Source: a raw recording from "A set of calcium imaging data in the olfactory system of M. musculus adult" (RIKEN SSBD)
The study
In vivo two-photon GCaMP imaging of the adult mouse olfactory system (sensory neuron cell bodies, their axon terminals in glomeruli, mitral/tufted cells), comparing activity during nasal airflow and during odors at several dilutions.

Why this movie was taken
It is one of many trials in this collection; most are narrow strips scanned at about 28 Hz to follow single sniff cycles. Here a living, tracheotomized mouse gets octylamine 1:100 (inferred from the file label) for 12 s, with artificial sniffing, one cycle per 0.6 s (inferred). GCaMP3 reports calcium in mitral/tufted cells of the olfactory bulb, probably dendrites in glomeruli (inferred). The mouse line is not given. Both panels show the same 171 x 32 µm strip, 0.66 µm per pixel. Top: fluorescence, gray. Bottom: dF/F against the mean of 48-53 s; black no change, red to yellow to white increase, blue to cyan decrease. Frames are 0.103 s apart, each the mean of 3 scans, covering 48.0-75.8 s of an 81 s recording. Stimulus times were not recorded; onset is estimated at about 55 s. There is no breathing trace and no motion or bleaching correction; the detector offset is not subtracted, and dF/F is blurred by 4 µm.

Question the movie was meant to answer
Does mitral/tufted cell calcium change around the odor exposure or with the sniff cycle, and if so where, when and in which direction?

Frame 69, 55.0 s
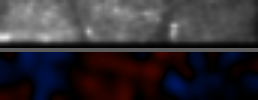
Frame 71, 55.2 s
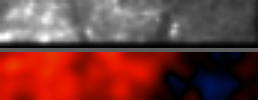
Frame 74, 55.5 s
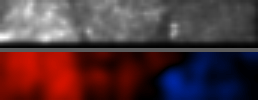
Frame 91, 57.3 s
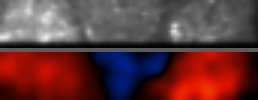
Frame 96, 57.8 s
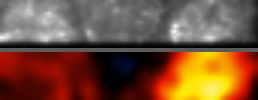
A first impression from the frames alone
The middle glomerulus moves to a new place in the sniff cycle and keeps it after the odor. At 55.2, 55.9 and 56.5 s the middle tufts crest with the brightest ones. From about 61 s they crest about 0.3 s later, roughly half a 0.6 s cycle, with the third glomerulus in between. After the odor the middle pulses still come late. A lasting phase change within one odor presentation suggests early-phase inhibition or altered sensory timing and not a fixed receptor latency. It is also a way for glomeruli to carry information in order of activation while amplitude falls.

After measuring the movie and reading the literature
Glomerulus flips sniff timing and keeps it afterward
In one imaged field, in four of four repeats with the same odor, one cluster of smell-relay nerve endings changed about 3-4 seconds into the odor from peaking in one half of each artificial sniff to peaking in the other half, and was still switched when the clip ended, about eight seconds after the odor should have stopped.

Controls without odor or with another odor, an airflow trace and images of the sensory terminals were not available, so this report establishes a timing change and not its cause. It concerns one glomerulus, in four trials of one odor.

Before odor, the left and middle glomeruli beat together with the artificial sniff, presumably the airflow-driven rhythm. They still do so during the first odor sniffs. Then the middle one changes. Its oscillation falls to a level indistinguishable from zero 3-4 s into the odor, in 4 of 4 trials, and regrows about half a cycle away. Pooling the trials, the middle favors the left's half of the sniff in 40 of 40 sniffs before odor and 12 of 12 in early odor, but 0 of 31 later in odor and 1 of 48 afterward (0 of 48 with other detrending). The left keeps its half in 31 of 31 and 43 of 48, though it is weak late and its crest wanders. In the main movie the right glomerulus crests in between.

The reversal covers the whole glomerulus. It survives changes of window and detrending, and removal of the right glomerulus's signal and of in-plane motion. Slow indicator decay could give at most 150 ms, and three-scan averaging cannot invert a 0.6 s rhythm. A small M-like rhythm in the neighboring bright blob and the lack of a depth record are the remaining motion doubts.

A null followed by reversal suggests two opposed components whose balance shifts. The level in the newly favored half rises in 4 of 4 trials. In the originally favored half it is unchanged in one, higher in two and lower in one during odor. Added drive and the reader's early inhibition are therefore not separated. 'Later' is also undetermined, because half a cycle late equals half a cycle early. The reader's falling amplitude is wrong: the rhythm is larger after the flip and stays about 0.08 in the main movie while the tonic offset response falls from 0.69 to 0.10.

The new phase lasts to the end of the clip, about 8 s after nominal offset, and has reset by each recorded baseline. Lingering octylamine could prolong it; loss of the right glomerulus's rhythm near 67 s argues against this without excluding it.

The nearest paper opened, PMC7378796, reports mitral phase advances of about 60 ms. The delay, the null and the outlasting phase are left as new, but the probable source paper on phase coding and the odor-afterimage paper could not be read. I call it a reproducible new case of a known kind.

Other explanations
1. Pump cycle changed for all: ~0.01. L keeps its phase in 31/31 sniffs during late odor and 43/48 afterward while M flips. Against this: L is weak late (0.014-0.031 after odor) and its fitted crest wanders from -67 to +39 ms, once +123 ms in trial 6 at 74-75.8 s.
2. Motion or focus: ~0.02. Regressing in-plane motion out of M leaves the shift at 270-314 ms in 4 of 4, amplitude nearly unchanged. Against: sniff-rate motion exists (up to 0.23 display px; bright-blob centroid up to 0.77 px in trial 10), no z trace exists, and the blob beside M shows a weak M-like rhythm after odor in 3 of 4 trials (0.014-0.029).
3. Light from R: ~0.01. Shift is 278-312 ms with R regressed out, and R's rhythm is 0.001-0.008 at 68-70.7 s.
4. Indicator lag: ~0.02 alone; at most 150 ms, and only 45 ms for tau 0.15 to 1 s.
5. Residual octylamine (a sticky amine, established knowledge) keeping an ordinary odor phase after nominal offset: ~0.35 for the post-odor part, the chief ordinary rival. R's rhythm stops near 67 s as M's offset rise starts, which argues against, but M may be more sensitive and R lies 7-10% below baseline.
6. Suppression in the original half (the reader's 'early-phase inhibition'): ~0.3. Trial 6 fits it, trials 9 and 10 do not by themselves.
7. Slowly rising odor or sensory latency change: ~0.25 for the delay; adaptation delays in PMC4672005 are ~4-24 ms.
8. Averaging or sampling: three-scan means reduce 1.67 Hz by only 5%. A rhythm at 8.0 or 11.35 Hz (heart rate range) could alias to 1.67 Hz, at gain 0.20 or 0.14; ~0.02, since L, M and R all lie near the 0.6 s pump period. dF/F display, gamma and light smoothing act on all ROIs alike and cannot invert one. The excerpt ends at 75.8 s, so duration is truncated. Probabilities overlap; several can hold together.

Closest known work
Nearest OPENED: PMC7378796 (passages). Same: odor changes the sniff phase of M/T output, and glomerular calcium sniff-locking is cited to Iwata. Differs: putative mitral spikes advance ~60 ms (268.6 to 206.7 ms), tufted timing hardly moves; no delayed half-cycle reversal or aftereffect in the passages read. What is left as new: the 3-4 s delay, the null, and the phase outlasting the odor.
PMC8059884 (passages): glutamate input to M/T dendrites facilitates, adapts or is suppressed over successive inhalations, sometimes returning slowly after odor, and M/T calcium follows it. Favors an input origin; no phase reversal in the passages read.
PMC6597857 (passages): artificial inhalation; M/T latencies more diverse than sensory input; feedforward inhibition suggested for late responses.
PMC4672005 (passages): adaptation delays of ~4-24 ms.
PMC3610170 (passages): offset responses can reflect sniffing changes in awake mice; limited here by artificial sniffing.
NOT opened: Iwata et al. 2017 (no open copy found), likely the closest for odor phase shifts; Patterson et al. 2013, PMC3761593 (not in the open collection), 'evolve after the first breath and persist as an odor afterimage', likely the closest for the aftereffect.

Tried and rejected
Steady precession: whole-clip spectra (M 1.70 against 1.67 Hz) suggested it; windowed fits show one step instead. A fixed early component plus added late drive as the sole account: not held up by trial 6, where the original half falls. Whole-frame x registration failed in two movies; replaced by phase maps, blob centroids and motion regression. Kinetics, light spread and aliasing: checks. A check was a coding error, rerun as a check. A check was refused (search quota), so the final search on phase reversal was not made. Frame interval taken as 0.1033 s; relative phases do not depend on it.

